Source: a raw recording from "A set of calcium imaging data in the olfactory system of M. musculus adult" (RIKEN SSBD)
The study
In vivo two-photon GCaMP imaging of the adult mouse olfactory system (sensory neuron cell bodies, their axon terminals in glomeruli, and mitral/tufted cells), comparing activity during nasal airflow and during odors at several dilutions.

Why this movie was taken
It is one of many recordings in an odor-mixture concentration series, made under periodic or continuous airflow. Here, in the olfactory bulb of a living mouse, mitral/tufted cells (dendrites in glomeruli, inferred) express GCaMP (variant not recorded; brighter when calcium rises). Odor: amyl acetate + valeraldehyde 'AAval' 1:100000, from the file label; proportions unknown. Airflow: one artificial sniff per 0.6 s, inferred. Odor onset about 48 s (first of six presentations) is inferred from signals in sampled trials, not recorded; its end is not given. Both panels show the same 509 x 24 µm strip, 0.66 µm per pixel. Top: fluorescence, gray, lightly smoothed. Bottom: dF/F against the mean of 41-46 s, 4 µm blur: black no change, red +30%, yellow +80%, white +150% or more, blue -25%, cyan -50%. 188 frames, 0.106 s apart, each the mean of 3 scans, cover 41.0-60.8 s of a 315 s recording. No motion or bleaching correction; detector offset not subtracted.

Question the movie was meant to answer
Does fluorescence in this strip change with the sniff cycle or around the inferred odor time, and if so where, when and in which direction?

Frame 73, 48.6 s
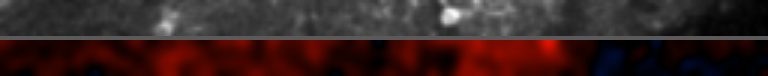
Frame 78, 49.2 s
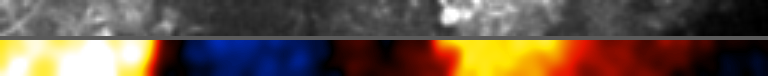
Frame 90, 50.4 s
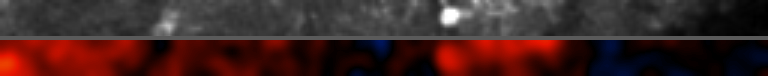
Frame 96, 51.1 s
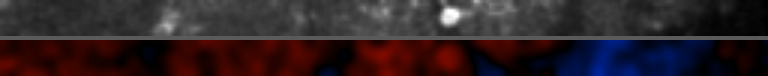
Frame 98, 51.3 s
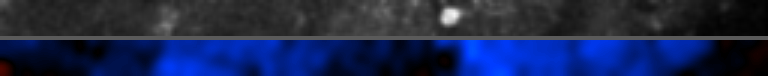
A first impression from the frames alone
Intermediate dendrites are lowered, not silenced, during the odor-like surge. While two other groups rise to about +90% and +135%, the intermediate dendrites keep pulsing but their crests stay below the mean, roughly 10-20 points under their usual level. They rise above it only near 50.3 s as the surge wanes. A lowered level with preserved pulses looks more like subtraction than loss of gain. The notes say the dip is only about 5-7% under continuous airflow, as if inhibition can mainly cancel ongoing airflow-driven activity. Lateral inhibition through periglomerular, short-axon or granule cells is known in the bulb; an odorant that reduces this glomerulus's receptor input would look similar.

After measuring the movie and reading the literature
Odor shrinks one patch's airflow pulses
While an odor brightly excites two neighbouring patches of smell-processing neurons, one patch between them loses about half of its airflow-driven calcium pulse for two sniffs, mostly from the peaks, and then recovers.

The cause could not be tested: there are no blanks, receptor-terminal images or GABA block, and each movie shows one presentation in the same strip.

Mitral and tufted dendrites here brighten with each artificial sniff before odor. At about 48.9 s two fields, A at the far left and D right of centre, surge to +135% and +88%. Field B between them falls instead: sniff means -13% and -12%, crests below the baseline mean, full-size pulse by the third sniff. B is lowered in 4 of 4 movies.

The first reader's description needs correction. The pulses are not preserved: crest-to-trough depth drops from 0.31 to 0.09 and then 0.20 while troughs change little. Over two sniffs B keeps 46% and 54% of its pulse in the 2 of 2 periodic movies, below all 137 overlapping baseline windows in each; the gray panel gives 48% and 57%. A steady subtraction misfits. Shrinkage about the trough, clipped subtraction and a sniff-locked subtraction following D by one frame all fit near noise, and on the second sniff alone the last fits best. Thus subtraction survives in phasic form.

Under continuous airflow B still dips: 6.7% and 7.9% in gray, against 18.8% and 16.0% under pulses. The dip relative to D's surge is about three to four times smaller. So the size of the loss seems to depend on ongoing airflow drive. A calcium floor could explain this, but the evidence depends on the reference: it holds against A, C and the dark edge and fails against D and E.

Each frame averages three scans, leaving five to six samples per sniff; this blurs crests equally before and during odor. Blur, colour coding and the unsubtracted offset rescale the dip but cannot create a two-sniff loss of gain (inference), and the gray panel agrees. Light from A or D would mask the dip or hold up its trough. Shifts are at most 0.4 px and E brightens in the same sniffs; axial motion was not measured. C is also lower in 36 and 35, so B may not be the only field lowered.

Lateral inhibition and reduced receptor input predict the same trace. The nearest paper opened, PMC8059884, reports suppressed mitral/tufted calcium very rarely paired with excitatory glutamate input, and notes that interglomerular inhibition also fits. Suppressed glomeruli are thus known; what may be new is the crest loss and its dependence on airflow pattern. Neither the likely source paper nor Economo 2016 could be read.

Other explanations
1) Constant or linearly drifting subtraction with intact pulses (first reader): about 2.3-2.5 times noise in both periodic movies; ~5%. 2) Sniff-locked subtraction, clipped subtraction and division: all near noise, order changes with the window; cannot be separated, so 'subtraction' in a phasic form survives. 3) Motion, focus, gain or haemodynamics: shifts <=0.4 px while E rises; axial motion and blood volume were not measured; ~4%. 4) Spill-over from A or D: adds light, so could mask the dip or hold up the trough but not lower crests; it could bias the apparent floor (inference; profile). 5) Chance: 0 of 64 and 0 of 344 overlapping windows, two-sniff gain below all 137 in each periodic movie; <1%. 6) Airflow change at valve switching: E keeps gain 1.08-1.13, so not a general flow loss, but a glomerulus-specific effect needs blanks; ~10%.

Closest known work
Nearest opened: PMC8059884: odor-suppressed M/T glomerular calcium, mostly without excitatory glutamate input, including artificial inhalation; its inhalation-triggered traces occasionally show fluorescence decreases. Not seen in the passages read: loss of an airflow pulse during odor compared with continuous flow. PMC11908152 (opened): suppressed M/T glomeruli, suppression scaling with excitation in 18 of 27 preparation-odor pairings; no airflow-pulse gain seen. PMC6367436 (opened): sparse optogenetic lateral inhibition, differing by respiration phase. PMC7335155 (opened): antagonism in receptor neurons, a peripheral rival. PMC9653434 (opened, abstract passage): subtractive cortical GABA inhibition. PMC7378796 (opened): sniff-locked GCaMP baseline. PMC3610170 (opened): no match. Economo 2016, PMC6474342 (tried, not open), on selective inhibition among glomeruli, may be closer than all of these; Banerjee 2015 not opened.

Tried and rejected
Constant and linear subtraction. My earlier claim that the dip nearly disappears under continuous flow: withdrawn, it is 6.7-7.9% vs 16-19% in gray. My earlier calcium-floor argument: weakened, it depends on the reference field. Earlier 'pure subtraction excluded': narrowed to steady subtraction. C as an alternative field: noisy, gain 1.03±0.41. Lags 2-3 frames fit poorly. Not tested: fine phase of the residual pulse, axial motion, held-out model comparison.

